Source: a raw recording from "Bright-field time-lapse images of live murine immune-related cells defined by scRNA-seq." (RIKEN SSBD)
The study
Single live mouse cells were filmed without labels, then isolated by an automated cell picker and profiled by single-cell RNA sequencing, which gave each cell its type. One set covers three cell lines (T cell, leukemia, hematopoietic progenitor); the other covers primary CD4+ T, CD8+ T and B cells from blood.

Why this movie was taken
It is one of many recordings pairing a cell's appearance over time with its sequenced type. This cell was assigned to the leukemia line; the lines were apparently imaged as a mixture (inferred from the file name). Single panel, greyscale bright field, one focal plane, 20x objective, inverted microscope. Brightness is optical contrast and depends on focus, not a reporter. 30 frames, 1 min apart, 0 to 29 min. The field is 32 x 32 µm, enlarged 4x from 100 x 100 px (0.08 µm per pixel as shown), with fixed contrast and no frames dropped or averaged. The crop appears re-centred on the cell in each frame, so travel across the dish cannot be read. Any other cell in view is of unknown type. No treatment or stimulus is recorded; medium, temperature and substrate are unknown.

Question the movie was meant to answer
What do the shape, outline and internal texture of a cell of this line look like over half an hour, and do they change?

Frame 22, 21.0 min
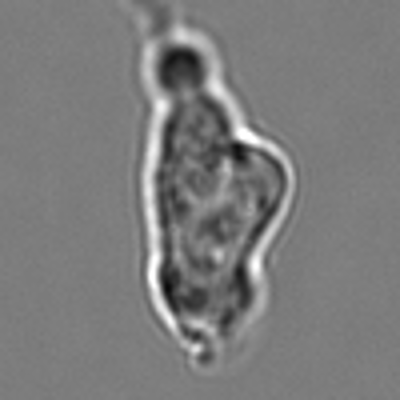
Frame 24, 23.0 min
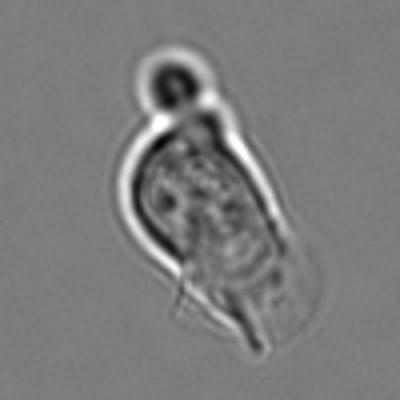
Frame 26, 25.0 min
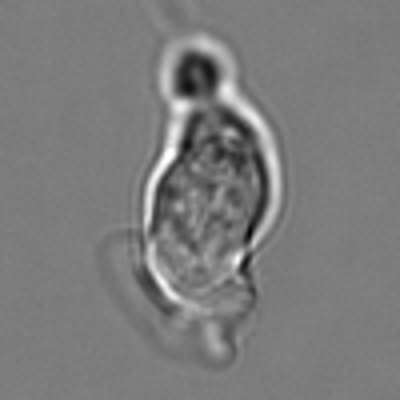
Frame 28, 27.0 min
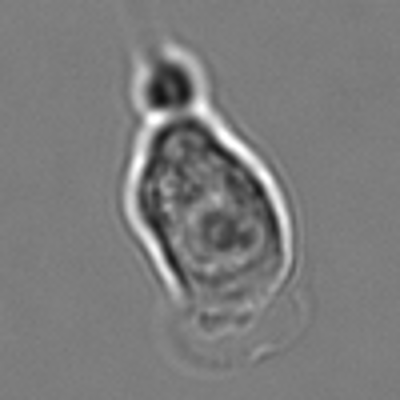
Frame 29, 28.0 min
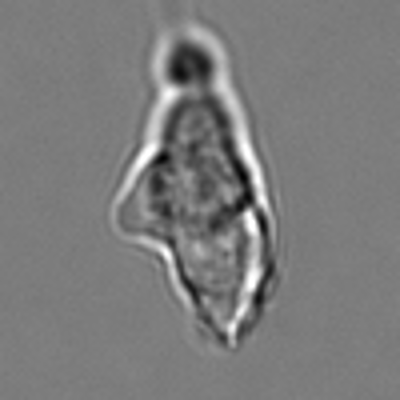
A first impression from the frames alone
The cell appears to run the same three-step collapse twice: crescent sheet, folded tip with flank bulge and narrow rear, then compact body with a residual rod. Seen: at 20 min a crescent sheet wraps the front. At 21 min it is gone, the front is a dense narrow tip, a bulge stands out from one flank and the rear is slender. At 22 min the bulge has merged into a rounded body that keeps a dense tip. At 27, 28 and 29 min nearly the same order recurs, with the bulge on the opposite flank. The notes treat each step separately. Inference: closing the front while the rear contracts may raise internal pressure that escapes through the side wall, so the flank bulge would be a consequence of front collapse and not an independent rival front. Limits: there are only two cases. The 21 min bulge is granular while the 28 min flap is smooth, the rear collar persists at 22 min but has refilled at 29 min, and the 6-7 min collapse lacks an equally clear bulge.

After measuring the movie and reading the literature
Side bulge after front sheet folds, seen twice
One crawling mouse leukemia cell lost its thin front sheet about six times in half an hour, and in only two of those six did a clear bulge stand out from its side, so a repeated pressure-driven programme is not shown.

The test this claim needs, whether flank bulges follow front-sheet loss more often than chance, could not be completed. My automatic bulge scores missed bulges plain to the eye, so bulges are counted by eye. No label, z-stack or sampling faster than one minute exists, so pressure, contraction and the order of events are untested.

The cell is a polarised, amoeboid leukemia cell with a dark tail knob at the rear and a restless front. The first reader proposed that it runs the same collapse twice and that closing the front raises pressure which escapes through the side.

What is seen is close to the description. At 20 and 27 min a thin sheet lies at the front. One minute later it is gone, the front is dense or folded, and a bulge stands out from one flank, on opposite sides in the two cases. A minute after that the body is compact with a dense tip or rod. Sheet area falls from 64 to 10 um2 and from 45 to 7 um2, on a steady background.

The repeated programme is not supported. The sheet is lost about six times. A clear flank bulge follows in 2 of 6, a shoulder or near-front bulge in 2, and none in 2. The rear narrows in the first sequence but not clearly in the second. The two sequences rank only 29th of 325 pairs for similarity, and the one from 5 min resembles the second better. One bulge is granular, the other clear.

Footprint including the sheet hardly changes as the sheet disappears, so folding, filling or rolling may explain its loss. The measured lengthening of the body is partly a mask effect, because the mask omits the sheet. Single-plane projection could turn a sheet into a rod and bring a bulge into profile; it cannot be excluded. The re-centred crop hides travel but should not create these outlines. No frames were averaged or dropped.

None of five other movies shows the ordered sequence. One leukemia cell, plate6_67, shows a flank bulge beside a crumpled front in one frame. I therefore claim nothing about the line as a whole.

The record describes none of this and no paper was found. The nearest opened paper describes free lamellar sheets in HL-60 cells; blebs, protrusion switching and tension-limited second fronts are also known. What is left as new is a coincidence in two of six events in one cell. I rate this ordinary leukocyte protrusion turnover with a modest, testable hypothesis attached.

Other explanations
1. Pressure release: front closure and rear contraction push out a flank bleb (about 12%). For: the smooth clear flap at 28 min, one similar bulge in plate6_67 frame 19, and published bleb mechanics. Against: only 2 of 6 losses have a clear flank bulge, the rear does not clearly narrow in the second run, the 21 min bulge is granular, and the footprint hardly drops at sheet loss. In plate6_67 the order of sheet loss and bulge was not established.
2. Competing second front: loss of the main sheet lowers membrane tension and frees actin assembly at the flank (about 6%). For: membrane-tension competition is documented in neutrophils. Against: no actin label, and no ruffle seen at the flank.
3. Projection or focus effect: the cell rolls, a face-on sheet becomes an edge-on rod, and an existing bulge comes into profile (about 5% as sole cause; may contribute). For: one focal plane, near-constant footprint, bulges on opposite sides. Against: the body outline itself changes. No z-stack can exclude it.

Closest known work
Nearest opened: PMC5614560 (passages). HL-60 pseudopods are thin free-standing lamellar sheets and rosettes, followed from extension to retraction; it separates them from blebs. Same: sheets on an amoeboid leukocyte. Differs: no sheet-loss to flank-bulge sequence in the passages read. Left as new: only the coincidence of sheet loss and flank bulge in 2 of 6 events of one cell, without a shown cause.
PMC5010735 (passages): zebrafish mesendoderm cells alternate actin-rich-protrusion runs with bleb-rich tumbles of a few minutes. Same: alternating protrusion types in one cell. Differs: cell type, in vivo, no flank bulge triggered by sheet collapse.
PMC3989058 (passages): review; blebs are pressure driven, cells switch between or combine blebs and lamellipodia, and less actin polymerisation goes with more blebbing.
PMC4900667 (passages): membrane tension restrains secondary fronts in neutrophils.
PMC9763939 (passages): confined leukemic B cells with uropods; no such sequence in the passages read.
PMC2808253 (passages): T cells bleb when microtubules are lost.
PMC7028084 (abstract only): partial Arp2/3 loss triggers blebbing in T lymphocytes.

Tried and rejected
The key test, whether bulges follow sheet loss more often than shuffled times predict, could not be completed. Four automatic flank-bulge scores failed: half-width prominence, chord height between concave points, double-shoulder profile and flank corner curvature. They missed the visible bulge at 21 min, or both positive controls, or were dominated by ragged sheet edges. Their nulls (p = 0.23 and 0.70; p = 1) went against coupling but are not counted. Bulge occurrence is by eye only, not blind, and bulges without prior sheet loss were not counted systematically. The uropod pick failed at frame 2 and was corrected by hand. The sheet mask includes some optical halo and missed most of the faint sheet at 6 min. I withdrew body lengthening as evidence against the pressure idea, because the body mask leaves out the sheet.

